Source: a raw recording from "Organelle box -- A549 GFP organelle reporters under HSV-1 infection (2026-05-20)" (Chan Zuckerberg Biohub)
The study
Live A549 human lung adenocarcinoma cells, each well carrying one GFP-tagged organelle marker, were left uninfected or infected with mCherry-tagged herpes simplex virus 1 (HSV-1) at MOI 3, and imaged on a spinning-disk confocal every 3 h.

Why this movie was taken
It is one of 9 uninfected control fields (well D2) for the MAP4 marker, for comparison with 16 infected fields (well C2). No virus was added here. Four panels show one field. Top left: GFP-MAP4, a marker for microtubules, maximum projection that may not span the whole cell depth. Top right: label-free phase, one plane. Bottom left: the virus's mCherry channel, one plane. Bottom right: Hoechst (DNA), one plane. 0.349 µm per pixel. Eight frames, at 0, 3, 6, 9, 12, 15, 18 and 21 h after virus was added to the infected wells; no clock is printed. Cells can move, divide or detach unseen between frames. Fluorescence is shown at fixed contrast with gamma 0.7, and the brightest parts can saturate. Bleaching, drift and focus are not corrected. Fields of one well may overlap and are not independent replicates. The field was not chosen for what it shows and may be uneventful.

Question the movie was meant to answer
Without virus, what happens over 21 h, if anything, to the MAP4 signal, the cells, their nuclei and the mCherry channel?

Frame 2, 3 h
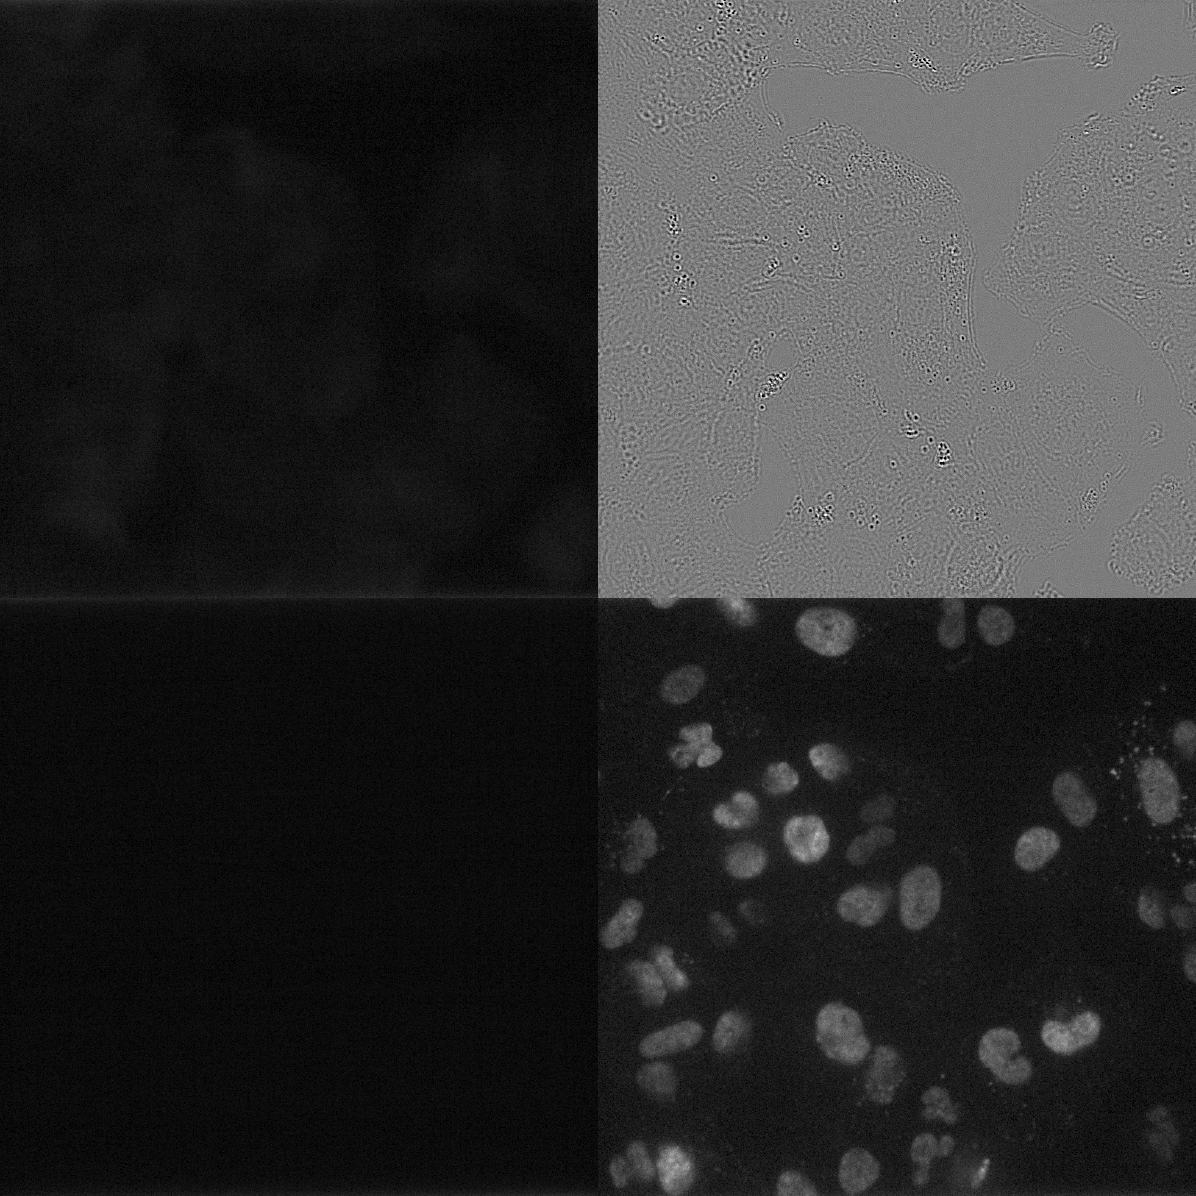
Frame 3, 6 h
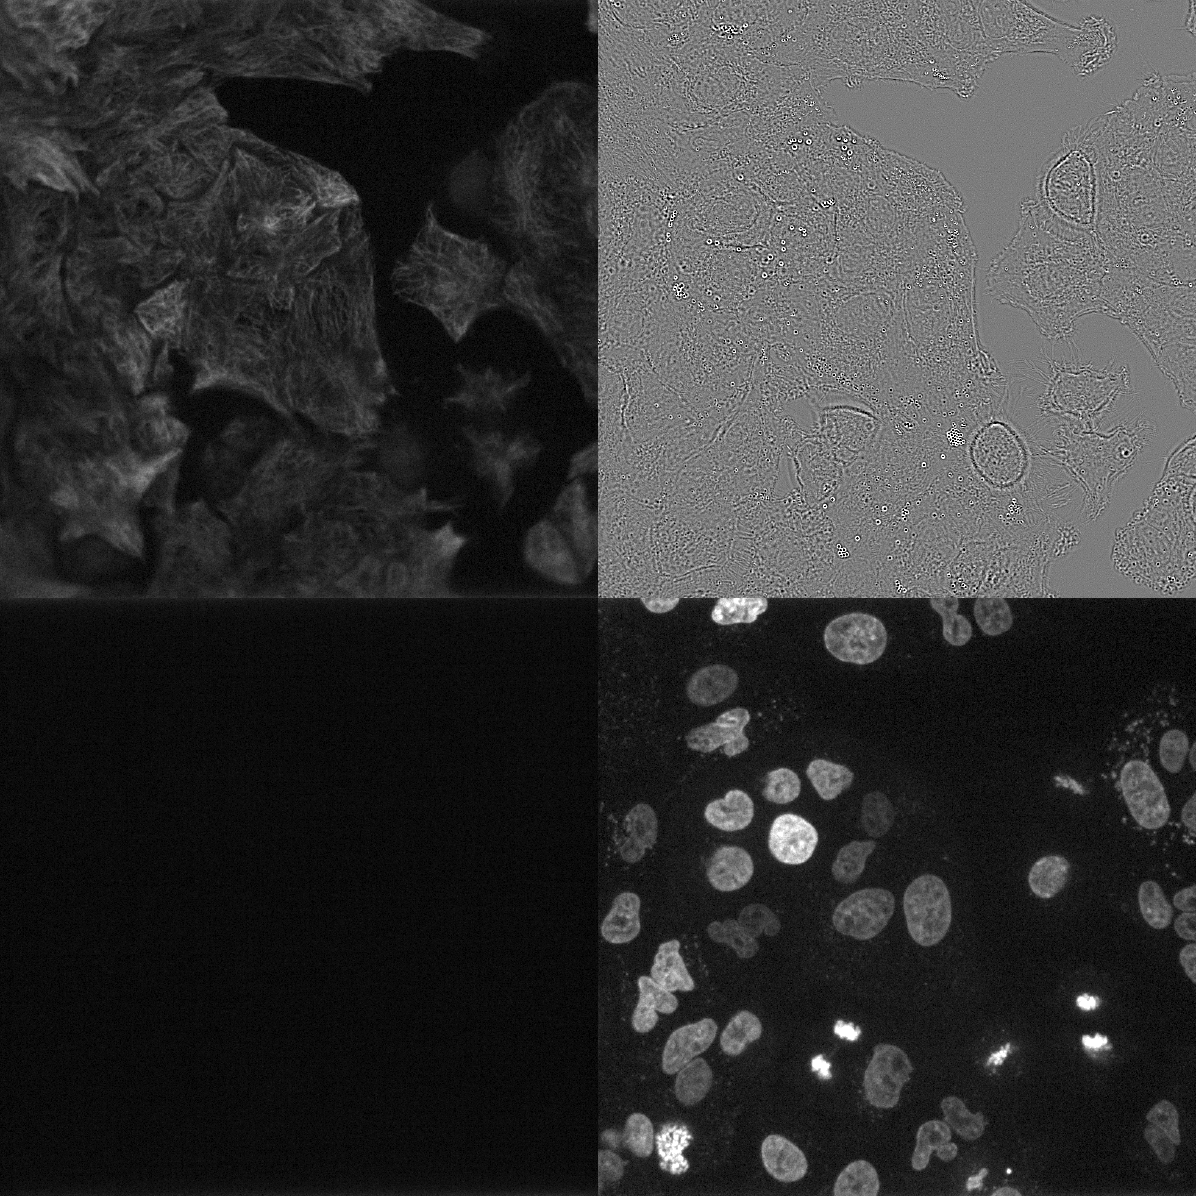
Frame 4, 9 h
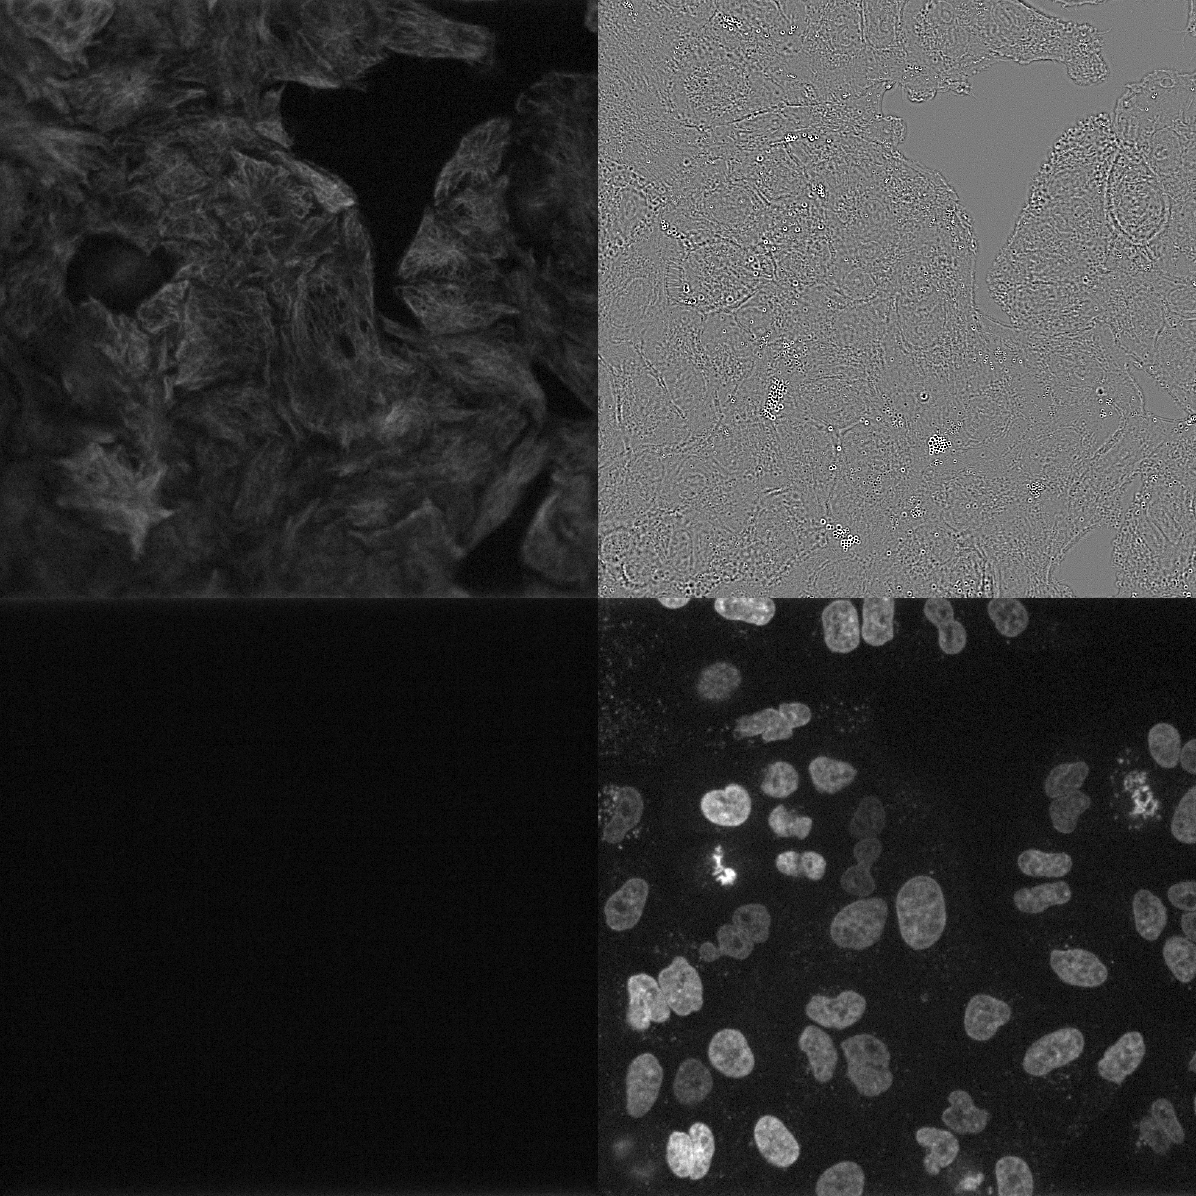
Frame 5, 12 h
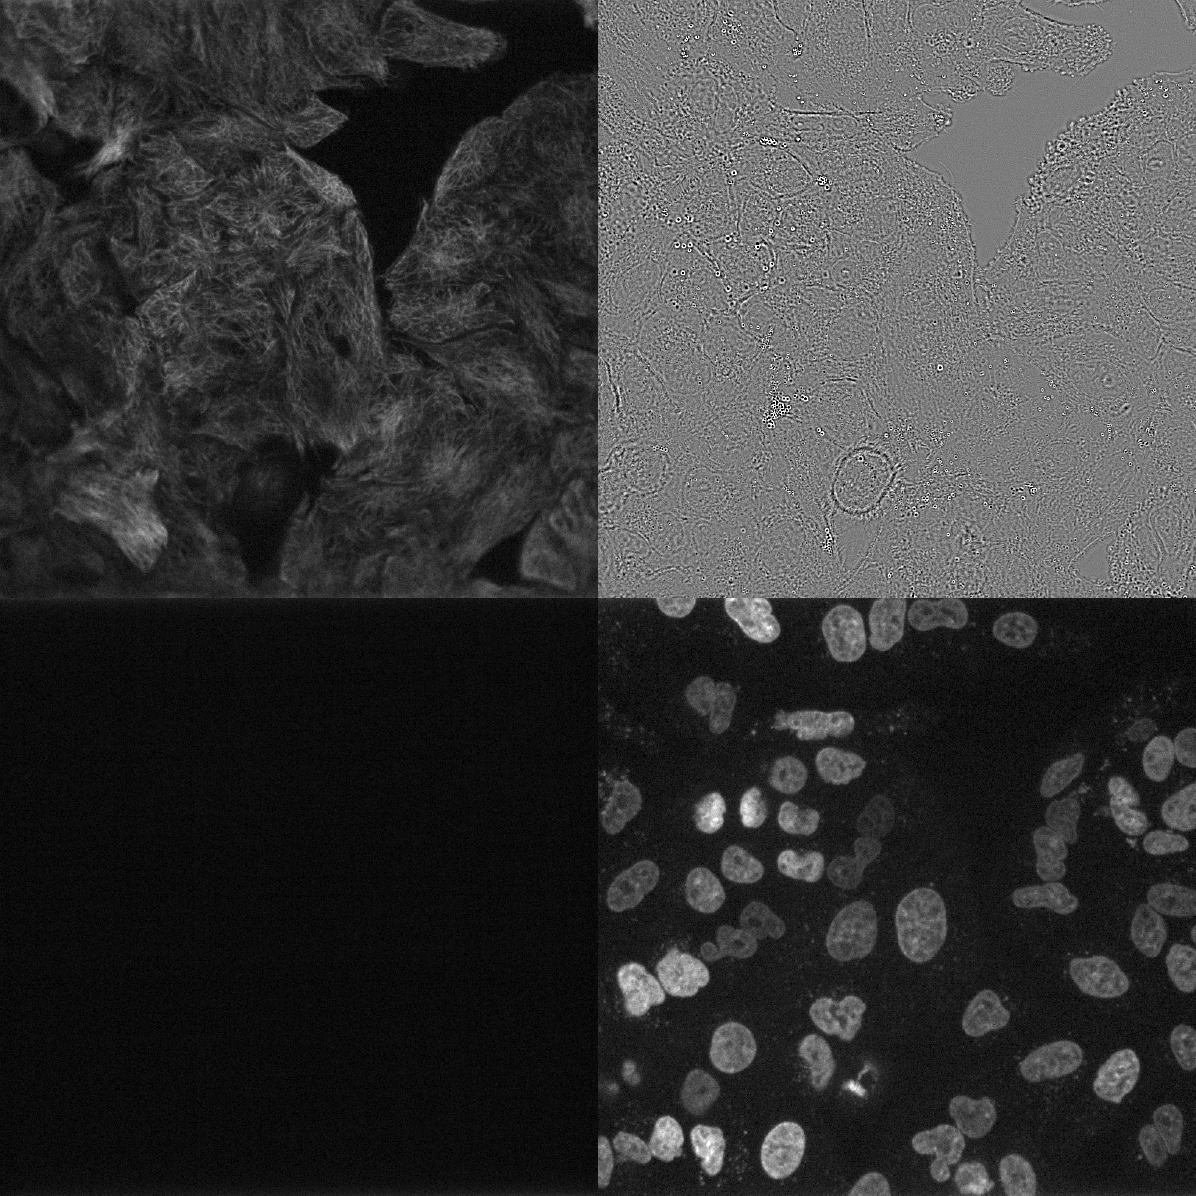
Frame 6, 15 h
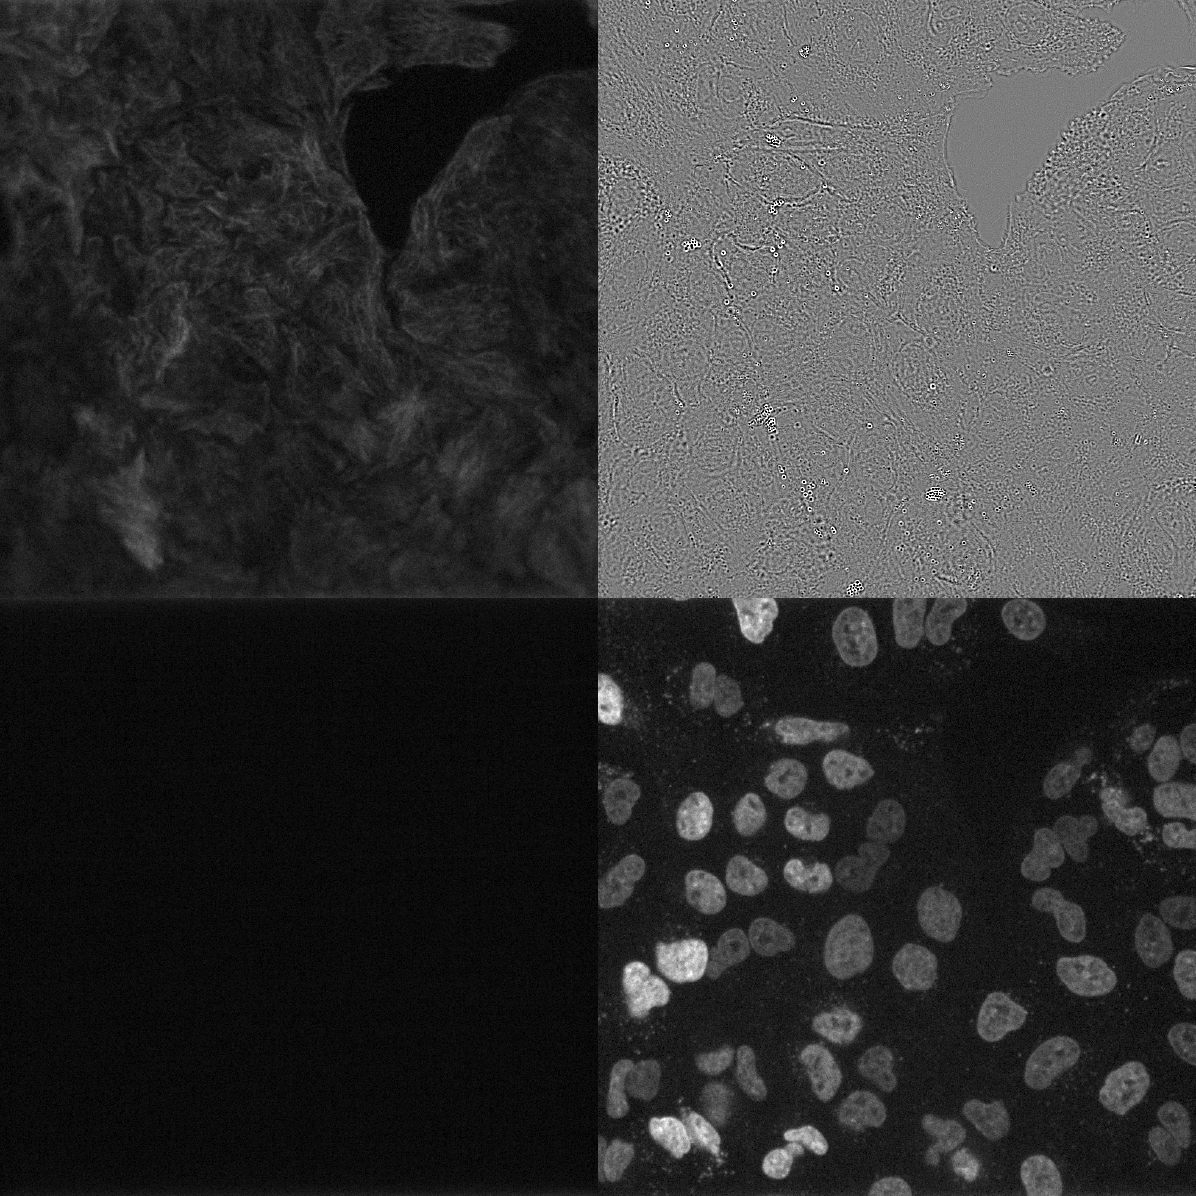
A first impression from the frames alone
Hoechst brightness matches between sisters but diverges between families: one pair brightens for many hours without dividing, another fades. Frames: the two nuclei that replace the left mitotic cell are moderate at 3-6 h, clearly brighter by 12 h and among the brightest in the field at 15-21 h. They do not visibly divide again. The probable daughters of the faint 0 h mitotic cell in the central sheet stay dim and are among the faintest nuclei at 21 h. In both families the sisters resemble each other. Established: Hoechst scales with DNA content and compaction, and live cells can export it through ABCG2, including in A549 side populations. Inference: this may be heritable dye efflux or permeability, or long S/G2 accumulation or endoreplication in the bright pair. An ordinary cell cycle allows about a twofold DNA rise, so a larger integrated rise would point to dye handling, compaction or focus. Height is a serious alternative, because Hoechst is a single plane and dim nuclei may sit outside it.

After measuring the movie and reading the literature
Sister nuclei share a DNA-dye brightness level
In one field of uninfected lung cancer cells, the two nuclei made by a division usually had similar DNA-dye brightness (10 of 12 pairs closer than a typical unrelated pair at the end), while families differed several-fold; one bright pair kept brightening, and why is untested.

First, what could not be tested: full-depth signal, efflux inhibition, terminal DNA content and cell-cycle phase. The cause of every brightness difference here is therefore open.

When a cell divides, its daughters start with matched DNA and matched shares of whatever sets dye entry and exit. In this field sister nuclei do have similar Hoechst brightness: 10 of 12 pairs at 21 h, and 7 of 7 to 11 of 13 earlier, are closer than a typical random pair. Sisters differ by 0.23-0.44 log2 units against about 1.0 after re-pairing and 0.85-1.16 for nearest non-sisters, and this holds without the two pairs the reader picked. In three other fields of the same well the pooled effect is weak (p 0.014-0.30). At 21 h, 3 of 24 pairs are over 2-fold apart.

The bright pair is real. It comes from the metaphase plate at 0 h; means rise from 372 and 358 at 6 h to 645 and 503 at 21 h while the field median falls. It is the only one of 10 families in which both sisters rose clearly. The dim pair is real, but "fades" is wrong for one sister, and the parent was already dim.

Ten mothers near division differ about 5-fold and predict their daughters' level (rho 0.89 just after division, 0.77 one usable frame later), so cell-cycle stage is unlikely to explain the differences between families. Dye handling, ploidy and imaging height remain. The level is not fixed: one bright pair in field_D_2_3 halved in nine hours.

The bright pair's climb may be approach to the next division (inference, about 45%). It is near one doubling and ends as bright as two mothers that then divided. But only 2 of 7 mothers followed in interphase rose beforehand, A1 exceeded a doubling, and the A nuclei have soft edges. Not dividing within about 20 h is unremarkable.

Could the images have made this? In part. Hoechst is one plane, reduced in size, with gamma and clipping. Gamma was inverted; clipping affects few pixels in the A pair and would hide, not create, a rise. A single plane can change brightness with height or shape, and sisters share height, so it could add to likeness. No projection or averaging over time is involved in this channel.

No paper accompanies the record. Variable Hoechst efflux in live cells is known (PMC6123973), as is the A549 side population (PMC2234429). What is left as new is a small count of alike sisters in one field. The practical message is a caution against reading single-plane Hoechst brightness as DNA content.

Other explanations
Lineage-set efflux such as ABCG2: fits sister likeness and the known A549 side population; no transporter or inhibitor data. About 35% as main source of the family differences.
Ploidy or aneuploidy: also inherited. The roughly 10-fold integrated gap between A and B at 21 h in nuclei of similar area looks too large for ploidy alone. About 20%.
Height or focus in a single plane: not excluded for A. Less likely for B, which is large with edges at the 30th-87th percentile of sharpness; against that, B2's edge width was 6.5 px at 12 h (field 3.3) while its other scored values after 3 h were 2.8-3.7, and several fits failed. The sharpness score also rises with noise in dim nuclei, which flatters B. Sisters sit at similar height, so height could itself make sisters alike. MAP4 correlates negatively with Hoechst at 6-15 h (rho -0.33 to -0.54) but not at 18-21 h, as flatter cells might. About 25%.
Endoreplication of A: no sign beyond roughly one doubling, but followed less than one usual cycle. About 5%.
Stable family trait: opposed by pair P1 in field_D_2_3, both daughters halving from 501/492 to 229/260 in 9 h (part may be decondensation after mitosis), by D daughters at half the mother's mean, and by C and M sisters that part.
Shared limited dye: total nuclear signal stays within about 16% from 6 to 21 h in 4 of 4 uninfected fields while counts rise; bleaching balanced by growth would look the same.

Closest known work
Nearest opened: PMC6123973 (passages). Same: live Hoechst 33342 signal per cell, DNA content of daughters summed, warning that live cells efflux the dye to varying degrees and that z-stacks help. Differs: H322 among its cells; no sister-likeness test in the passages read. Left as new: only the count of alike A549 sisters and the mother-daughter correlation in this field.
PMC3240619 (passages): Hoechst nuclei tracked through division. Differs: mouse and zebrafish cells; dye used for tracking, not as an inherited level, in the passages read.
PMC2234429 (passages): A549 side population by Hoechst, ABCG2 up 2.5-fold. Differs: flow cytometry, no lineage.
PMC3405118 (passages): single MCF-7 cells with more transporter activity in 4c than 2c cells, which would tend to lower dye in G2 and so counts against a simple G2 rise. No sisters in the passages read.
PMC6000669 (abstract only): A549 side population about 5.9%, falling to 0.32% with verapamil.
PMC6418128 (abstract only): sister mouse ES cells share transcriptional activity, the general kind.
PMC6039982 (abstract only): correlations within A549 pedigrees under a toxin; not Hoechst.

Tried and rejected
Frame 2: rejected as defocused. Edge-width fit: failed for many nuclei, including about half of the A and B measurements, so only supporting; it does see blur (median 4.8 px in frame 2 against 3.3-3.8 elsewhere). First mother-daughter test: chosen frames were uneven, replaced by fixed rules in a check. C at 15 h dropped (both sisters gave one merged object) and I at 9 h (pair joined). L2 not followed at 21 h; M, L and P3 links are less certain. Partial outlines (B1 at 12 h, C1 early, the bright nucleus of field_D_2_3 at 12 h) distort integrated values, so the integrated rises of B1 (1.6-fold) and C1 (3.1-fold) are not relied on. Ambiguous divisions in other fields were left out. All links were made by hand with brightness visible, which could favour alike sisters; re-pairing tests treat pairs as independent and were not corrected for repeated frames.

